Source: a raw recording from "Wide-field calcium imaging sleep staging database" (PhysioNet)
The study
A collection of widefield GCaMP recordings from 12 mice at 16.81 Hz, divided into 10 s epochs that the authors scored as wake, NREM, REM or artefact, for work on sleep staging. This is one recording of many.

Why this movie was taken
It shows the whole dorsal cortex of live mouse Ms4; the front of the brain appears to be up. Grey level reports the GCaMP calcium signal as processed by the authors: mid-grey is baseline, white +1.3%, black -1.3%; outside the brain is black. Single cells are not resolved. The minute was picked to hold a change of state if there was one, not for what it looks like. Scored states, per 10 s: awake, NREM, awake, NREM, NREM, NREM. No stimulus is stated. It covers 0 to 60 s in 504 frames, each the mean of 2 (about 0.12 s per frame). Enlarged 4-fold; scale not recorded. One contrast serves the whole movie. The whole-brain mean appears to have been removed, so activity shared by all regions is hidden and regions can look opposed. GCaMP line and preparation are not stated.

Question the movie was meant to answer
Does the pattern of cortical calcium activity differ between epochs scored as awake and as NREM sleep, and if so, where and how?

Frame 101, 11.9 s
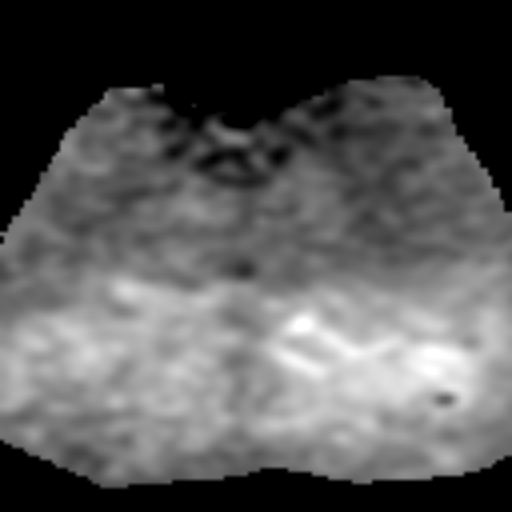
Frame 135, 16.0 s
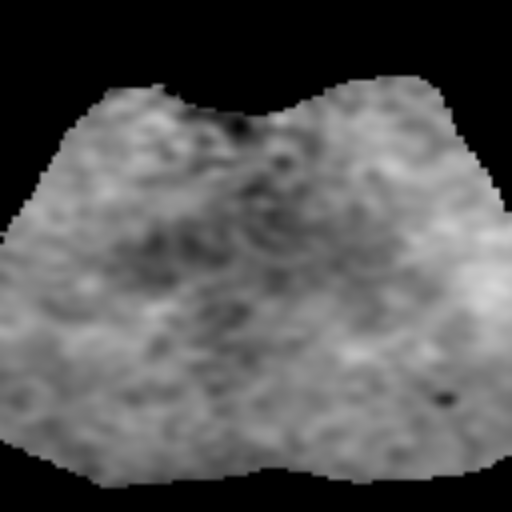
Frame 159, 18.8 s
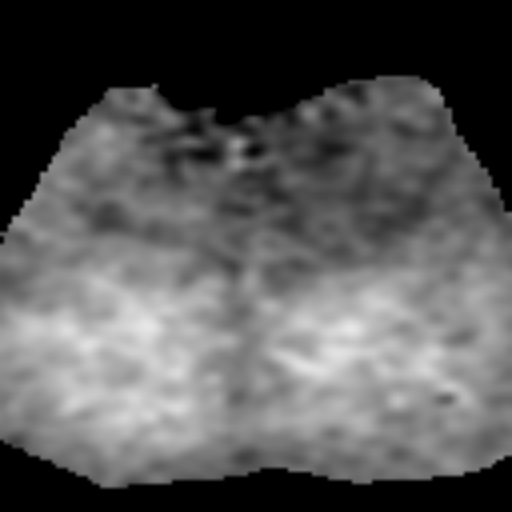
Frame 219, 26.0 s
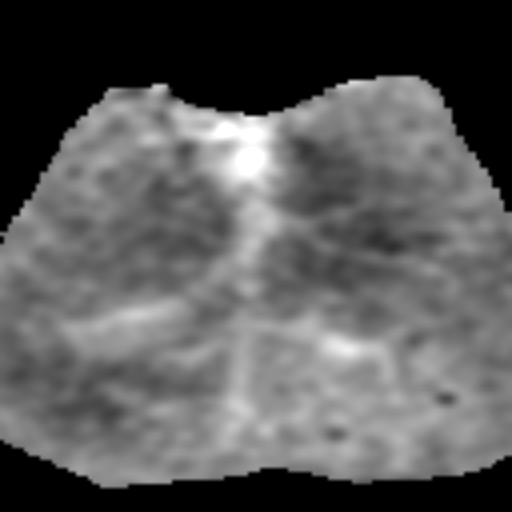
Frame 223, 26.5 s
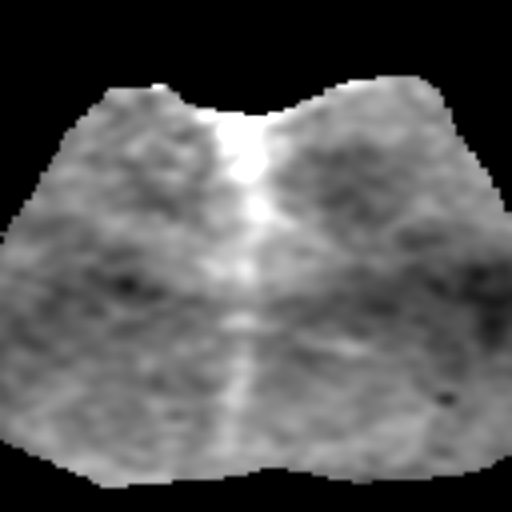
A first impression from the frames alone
Posterior bouts start smooth and become vessel-patterned one to two seconds later, often farther forward. Seen: the posterior excess is smooth at 10.3 s but carries sharp branching streaks at 11.9 and 13.6 s. The same order recurs from 18.8 to 20.5-22.2 s, 42.7 to 43.7 s and 51.8 to 53.0 s. Several times the weight also moves from visual toward parietal or posterior somatosensory cortex as the streaks appear. The notes treat streaks one at a time as contamination and do not describe a repeated order. Inference: a neuronal bout may come first and its vascular response second, so one map would show both halves of neurovascular coupling. Bright streaks could then be over-corrected blood absorption or a local fall in blood volume. If so, part of the apparent forward spread is vascular. The sampling is sparse, and new visual rises (for example at 20.5 s) overlap some transitions.

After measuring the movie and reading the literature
Vessel-like pattern trails cortical activity by one second
In four recordings from one mouse, a broad glow at the back of the cortex tends to be followed about one second later by a sharp, fixed, vessel-like pattern, probably leftover blood-flow signal in images meant to show only nerve-cell activity.

The tests that would settle the cause (raw, reflectance or calcium-insensitive channels) cannot be run on this record. What can be tested is the order of events, and it holds in this mouse.

When activity rises at the back of the cortex, a smooth bilateral glow appears first. About a second later the region, and parietal cortex in front of it, carries sharp branching streaks. At full frame rate this is plain, and the streak maximum follows the visual peak in 4 of 4 named bouts, though the second is mixed.

The streaks are one fixed pattern: 45% of fine-scale posterior variance, shared by all four Ms4 recordings and absent in two other mice. Read with templates made from other recordings, visual streaks lag visual activity in 4 of 4 Ms4 recordings (0.83 to 1.31 s) and 12 of 12 thirds. Single events are looser: 39 of 64 (p=0.052), and only 7 of 17 in the NREM-REM recording. Streaks are slow, with 3% of power above 0.5 Hz against 45% for visual activity. In three of four recordings bright- and dark-streak pixels share fast activity but differ several-fold in slow activity. A static shadow over active tissue would not do that.

The best reading, inferred at about 70%, is leftover blood signal. Haemoglobin follows GCaMP by 0.65 to 0.86 s in mice, and vessel-shaped residue is the known sign of imperfect correction. Untested are whether the streaks are vessels and why they are bright.

Processing could have made them. The whole-brain mean has been removed, and in simulation a removed signal that was slow and trailed posterior activity by 1 s, with unequal pixel gain, reproduces the lag; fast, unrelated or absent hidden signals mostly do not. Such a signal would itself most simply be vascular. Edge motion also remains open, since the two spots used as motion probes proved uninformative.

The forward movement is the weaker half. Parietal cortex as a whole lags clearly in 1 of 4 recordings, and pixels neutral to the streaks in 2 of 4. Part of the apparent spread is probably vascular, but a small real spread may coexist, and my subtraction is partly circular.

Against generality, the leading fine pattern of Ms10 and Ms7 shows no 1 s lag. The claim is limited to one mouse. The nearest paper opened is PMC5648115; what is left as new is only that the sequence can be read from the processed calcium movie alone. Biologically it is ordinary neurovascular coupling; practically, slow wake-NREM differences in parietal cortex of this mouse should be checked for blood signal.

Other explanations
1. Mean removal with unequal pixel gain, about 0.15. Mean removal is real: the whole-mask mean varies about 2% as much as a typical pixel. In simulation a hidden slow signal trailing posterior activity by 1 s reproduces the lag in 4 of 4 recordings; a fast or unrelated hidden signal does so in only 7-35% of runs; pure gain in 0 of 4. So projection could have produced the streaks, but only if the removed signal was itself slow and delayed, which is most simply blood again.

2. Motion or vessel-edge displacement, about 0.1. For: streaks mostly horizontal (gradient energy ratio 2.6 against 0.6 in Ms7) and in bright-dark pairs; one spot covaries with them (r 0.31-0.63). Against: the second spot hardly does, and both spots follow visual activity at zero lag in 4 of 4, so they act as local tissue and are poor motion probes. Not decisively tested.

3. Static shadows over a real forward neuronal spread, about 0.04. Against: wrong lag and wrong frequency content. A small real spread may coexist: neutral parietal pixels lag 0.48 s in 2 of 4.

4. Slow flavoprotein autofluorescence, about 0.01: should be diffuse.

5. Noise or a visibility threshold: rejected. Random and mirrored templates carry about a tenth of the amplitude.

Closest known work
Nearest: PMC5648115 (passages read; GCaMP6 in awake and anaesthetised mice; I believe the same laboratory, from memory). HbO2 lags evoked GCaMP6 by about 0.65 s, and about 0.86 s is cited for spontaneous HbT. Same: the delay. Different: haemoglobin was measured in its own channels and little contamination was reported after correction.

PMC5003860 (passages read): uncorrected GCaMP images show strong vessel artefacts from haemoglobin. Same kind of contamination; the passages read do not describe a smooth-then-streaked order in processed sleep data.

PMC10592480 (passages read): neural events are followed by HbT rises in awake mice, a 1.5 s lag is used, and correction is judged by loss of vessel-like artefacts.

PMC12119086 (passages read): GFP changes of either sign by depth and area, tied to vessel size; two-photon.

PMC7758068 (opened, no passage matched; abstract): larger vascular fluctuations in NREM.

Left as new: only the demonstration, in one mouse, that the order can be read from the processed calcium movie alone.

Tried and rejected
- Repeated frames: absent.
- Random and mirrored templates: about a tenth of the real amplitude. Random templates still reach mean |peak r| 0.26-0.35, so amplitude and lag asymmetry, not peak r alone, carry the case.
- Instantaneous coupling: r 0.05-0.26.
- Event trigger: 12/16, 10/17, 7/17, 10/14; p against random times 0.004, 0.060, 0.556, 0.039.
- Reverse trigger: a visual maximum above 1 sd lies near 13 of 14 streak rises, but one follows the rise, and the gain over chance is modest (p=0.033).
- Dust as a motion probe: failed, because spots follow local tissue.
- Subtracting the streaks removes the late parietal part (asymmetry 0.29 to -0.15 in fc12), but this is partly circular.
- Ms10 and Ms7: leading pattern near zero lag or negative in split halves; some components in bandpassed data gave 0.95 and 1.79 s with arbitrary sign, uninterpretable without a vessel map.

